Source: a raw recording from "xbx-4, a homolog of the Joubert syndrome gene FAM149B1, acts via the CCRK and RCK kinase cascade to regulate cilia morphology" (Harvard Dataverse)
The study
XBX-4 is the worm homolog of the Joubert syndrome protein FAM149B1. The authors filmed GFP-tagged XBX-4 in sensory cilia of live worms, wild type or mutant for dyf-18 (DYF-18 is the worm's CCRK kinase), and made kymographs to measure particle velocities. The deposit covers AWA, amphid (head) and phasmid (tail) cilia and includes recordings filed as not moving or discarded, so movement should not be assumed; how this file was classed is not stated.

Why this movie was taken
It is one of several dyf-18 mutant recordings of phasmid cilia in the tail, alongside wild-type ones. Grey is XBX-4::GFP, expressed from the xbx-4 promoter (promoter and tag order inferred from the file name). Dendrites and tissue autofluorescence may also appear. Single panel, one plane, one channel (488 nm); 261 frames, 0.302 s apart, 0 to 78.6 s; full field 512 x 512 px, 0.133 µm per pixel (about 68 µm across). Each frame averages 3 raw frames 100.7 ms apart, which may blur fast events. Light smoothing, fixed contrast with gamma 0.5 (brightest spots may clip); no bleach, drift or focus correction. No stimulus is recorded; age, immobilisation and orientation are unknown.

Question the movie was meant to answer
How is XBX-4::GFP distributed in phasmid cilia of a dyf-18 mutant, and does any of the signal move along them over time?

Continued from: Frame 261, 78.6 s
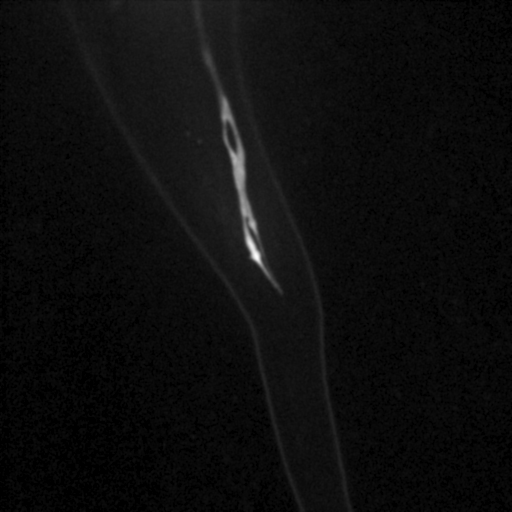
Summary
Phasmid neurons sense chemicals through cilia at the ends of their dendrites. In wild-type worms, kinesin and dynein carry intraflagellar transport (IFT) trains along the axonemes, and kinases including CCRK tune cilium length and this traffic; losing DYF-18 elongates cilia [PMC9391949]. From 0 s, XBX-4::GFP filled a roughly 27 µm bundle continuing from a faint dendrite. Two strands parted around a proximal gap, merged, parted again and narrowed to a thin tip. Signal was strongest in the distal part, before the tip.

That framework persisted to 78.6 s, but one thin strand was active. Along the outer distal strand, patches 10–25% brighter than their surroundings crept tipward: one from 0 to about 33 s, a second from about 30 to 60 s, a third from about 62 s. The first two each covered about 5–6 µm, at 0.14–0.15 µm/s at first and 0.2–0.3 µm/s nearer the tip. The bundle bleached steadily. Sudden focus steps at 26.0, 39.0–39.3 and 72.2–74.3 s brightened the dendrite or proximal strands, and the last two dimmed distal parts and brought up two specks beside the gap; these are not XBX-4 delivery. A faint narrow line about 3 µm long continued beyond the tip without growing.

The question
The movie largely answers it. XBX-4 runs along the paired processes and is enriched distally, with much weaker signal in the dendrite. Without a base marker, I cannot say how much of the bundle is cilium.

Some of the signal moves, slowly and toward the tip, in the outer distal strand. No clear movement at typical IFT speeds (0.5–1.3 µm/s) appears in any strand, although weak or frequent small trains could be hidden by resident protein, clipping or averaging. In the deposit's two wild-type recordings, the label spans only about 8–9 µm and is brightest toward the base, so this worm's long, distally loaded pattern is probably a mutant effect; few animals were compared. One wild-type bundle also shows tipward streaks, at roughly 0.3–0.5 µm/s, so movement itself does not require DYF-18 loss, and whether the mutant is slower needs more worms.

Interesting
1. The XBX-4 patches move several times slower than ordinary trains and speed up toward the tip. They could be cargo on hindered motors, clusters on the membrane, or travelling swellings. That they move is clear; the mechanism is a guess. Imaging XBX-4 with an IFT protein and a membrane marker would test this.

2. The two distal strands carry unequal XBX-4: one is dense, its neighbour thin and dim (0.0 to 78.6 s), and only the thin one shows movement. PHA and PHB may load or retain it differently, or resident protein may mask movement in the dense strand. Cell-specific XBX-4::GFP with z-stacks would help.

3. The distal enrichment outlasts the time in which a free excess would probably spread, suggesting an anchor, active replenishment or greater local volume. Confidence is moderate, because clipping hides small changes. Unclipped imaging with a volume marker, then half-segment photobleaching with and without DYF-18, would help separate these.

